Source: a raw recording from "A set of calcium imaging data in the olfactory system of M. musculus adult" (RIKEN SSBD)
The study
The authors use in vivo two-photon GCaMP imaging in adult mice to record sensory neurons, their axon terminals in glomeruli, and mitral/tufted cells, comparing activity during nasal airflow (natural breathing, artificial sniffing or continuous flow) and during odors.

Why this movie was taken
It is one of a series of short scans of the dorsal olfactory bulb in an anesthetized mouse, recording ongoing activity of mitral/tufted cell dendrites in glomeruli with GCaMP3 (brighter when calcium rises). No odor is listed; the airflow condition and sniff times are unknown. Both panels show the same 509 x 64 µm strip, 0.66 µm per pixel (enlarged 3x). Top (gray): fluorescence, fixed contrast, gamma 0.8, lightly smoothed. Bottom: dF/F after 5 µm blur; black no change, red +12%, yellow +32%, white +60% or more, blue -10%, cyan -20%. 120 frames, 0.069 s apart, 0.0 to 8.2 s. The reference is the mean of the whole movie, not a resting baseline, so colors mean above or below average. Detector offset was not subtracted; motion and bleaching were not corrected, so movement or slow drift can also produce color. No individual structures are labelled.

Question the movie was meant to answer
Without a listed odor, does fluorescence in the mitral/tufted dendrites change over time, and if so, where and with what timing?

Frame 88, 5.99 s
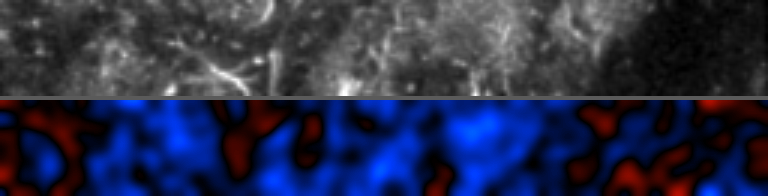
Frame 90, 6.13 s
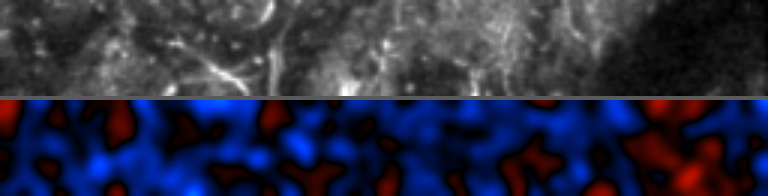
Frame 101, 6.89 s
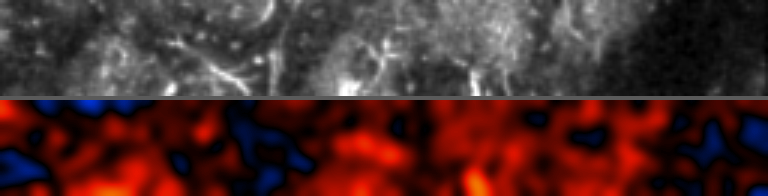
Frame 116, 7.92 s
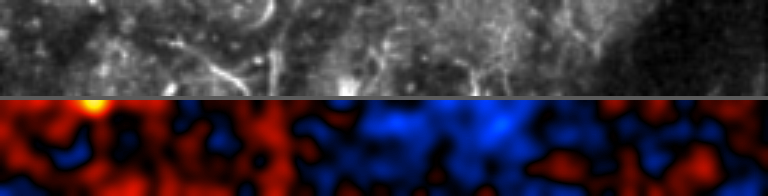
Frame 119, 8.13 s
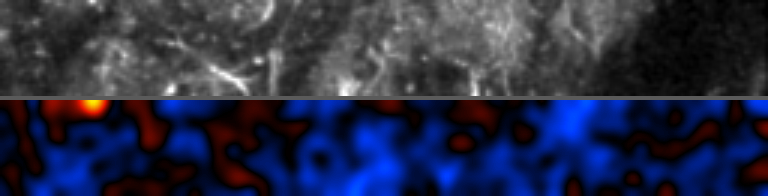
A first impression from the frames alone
One mitral/tufted trunk base holds a calcium-like rise while the tuft above it falls to average. Seen: from 6.48 s the trunk base jumps within two scans to about 20% above its mean. It is still strongly raised at 6.75 s, when the tuft around and above it is near average or slightly below. It fades to about 10% by 7.17 to 7.24 s and to average by about 7.5 s. The trunk looks brighter in the fluorescence too, without shifting or widening. The upper part of the trunk is not clearly raised. Known: GCaMP3 halves in about 0.2 s, so a 20% plateau lasting about 0.35 s needs continued calcium entry. Inference: one output neuron may have fired a burst that loaded its thick trunk more than its fine tuft, or a calcium event may have stayed near the trunk. It differs from the shared rhythm in place, onset and duration.

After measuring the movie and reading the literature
One bulb dendrite stays bright nearly one second
In an anesthetized mouse's smell centre, one short nerve-cell branch brightened once for about 0.9 seconds while the tissue around it kept its ordinary flicker, probably because a single cell became active among many.

What cannot be tested comes first. There is no calcium-insensitive channel, no breathing trace, and no soma or own tuft of this neurite in view, and this is one event in one neurite. Cause and cell identity are therefore inferred.

The brightening itself is real. The color-map value goes from average at frame 94 to +20% at frames 96-97 and returns to average by about 7.5 s. On the neurite, against its own preceding level, it is 35-47%. The changed pixels trace the neurite, and the event exceeds shifted-template and random-patch controls. Image shift, sharpening and focus proxies do not reproduce it. Blur in the lower panel spreads it and lowers its amplitude, and clipping and gamma distort its size in the upper panel, but neither could create it, because it appears in both panels, including unclipped pixels. Using the whole-movie mean as reference lowers the stated percentage slightly. An axial movement of this structure alone is unlikely but not excluded.

The claim about trunk and tuft is not supported. The visible trunk rises along its length with a taper, not only at its base. The tuft value at 6.75 s is a trough of a roughly 2.7 Hz oscillation. No tuft pixel in the plane followed the event, which leaves a trunk-confined event possible; but the tuft pools many cells, and an oblique neurite leaving focus would look the same. Nor was the activity strictly private: the neighbouring trunk rose about 20%.

The claim of continued calcium entry is undecided. One step with a 1.0 s decay fits as well as two inputs; repeated entry is favoured only if decay is assumed faster. I had also thought the event was tied to the breath-like rhythm. It begins at a shared upstroke, but the rise phases of seven events do not cluster, and the trunk's own rhythmic correlation is only marginally above chance after background subtraction. I drop that claim.

Small isolated brightenings occur in both other testable movies. The simplest account is a spike-related calcium rise in one cell, diluted in the pooled glomerular signal. The nearest paper opened, PMC7378796, already shows ongoing sniff-coupled activity in single bulb output neurons, and PMC6597857 shows cells of one glomerulus differing in timing. What remains new is only this example. The record has no paper text, and the probable source paper could not be opened.

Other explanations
(a) Calcium confined to the trunk, or trunk loaded more than its own tuft: about 0.08. For: 0 of 836 smoothed tuft pixels exceed Z 4 for the event template (max 3.1). Against: this only shows no follower in the imaged plane; the cell's own tuft is not traced, a thin branch could be diluted, and the upward taper fits an oblique neurite leaving focus. 
(b) Several bundled neurites, or another labelled cell type: about 0.10; the neighbouring trunk's +20% fits some co-activation. 
(c) Axial movement or another optical artefact of this structure alone: about 0.06. Against: neighbours and sharpness unchanged. Not closed without a second channel. 
(d) Noise or display scaling: about 0.02. 
(e) Only a larger cycle of the shared rhythm: about 0.02; it spans troughs and is several times larger.

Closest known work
NEAREST: PMC7378796 (passages opened): sniff-locking seen in GCaMP6f signals of single principal neurons, anesthetized and awake. Same: ongoing activity of single output cells. Different: no isolated 0.9 s dendritic event in the passages read. 
PMC6597857 (passages opened): glomerular neuropil is the sum of mitral and tufted primary dendrites, while individual cells of one glomerulus differ in timing. Different: odor-evoked, somata. 
PMC5890244 (passages opened): sister M/T cells differ in timing; electrophysiology, odors. 
PMC3610170 (passages opened): respiration-modulated M/T GCaMP2 signals; population level. 
PMC5329072 (passages opened): its introduction says mitral spikes can start in the tuft and propagate to the soma; slice. 
PMC4630588 (passages opened): GCaMP3 decay 222-245 ms in cardiac myocytes, not neurons. 
PMC3578271 (passages opened): most odor-responsive juxtaglomerular cells fire without odor. 
LEFT AS NEW: only this single example in a dendritic trunk.

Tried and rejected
Rejected as the cause: lateral shift, sharpening, clipping, random-patch noise. 
Withdrawn from my first draft: a burst lasting two or three breaths. A single step with slow decay fits equally well and event onsets are not phase-clustered. 
Left-side spots flagged by regression (Z 6-9) are not assigned to this neuron; two traced ones follow the shared cycle, and similar-sized spots arise with shifted templates. 
Censuses in checks failed their positive control (they missed this trunk), so their counts are not used as rates; a check missed a weaker branch event.

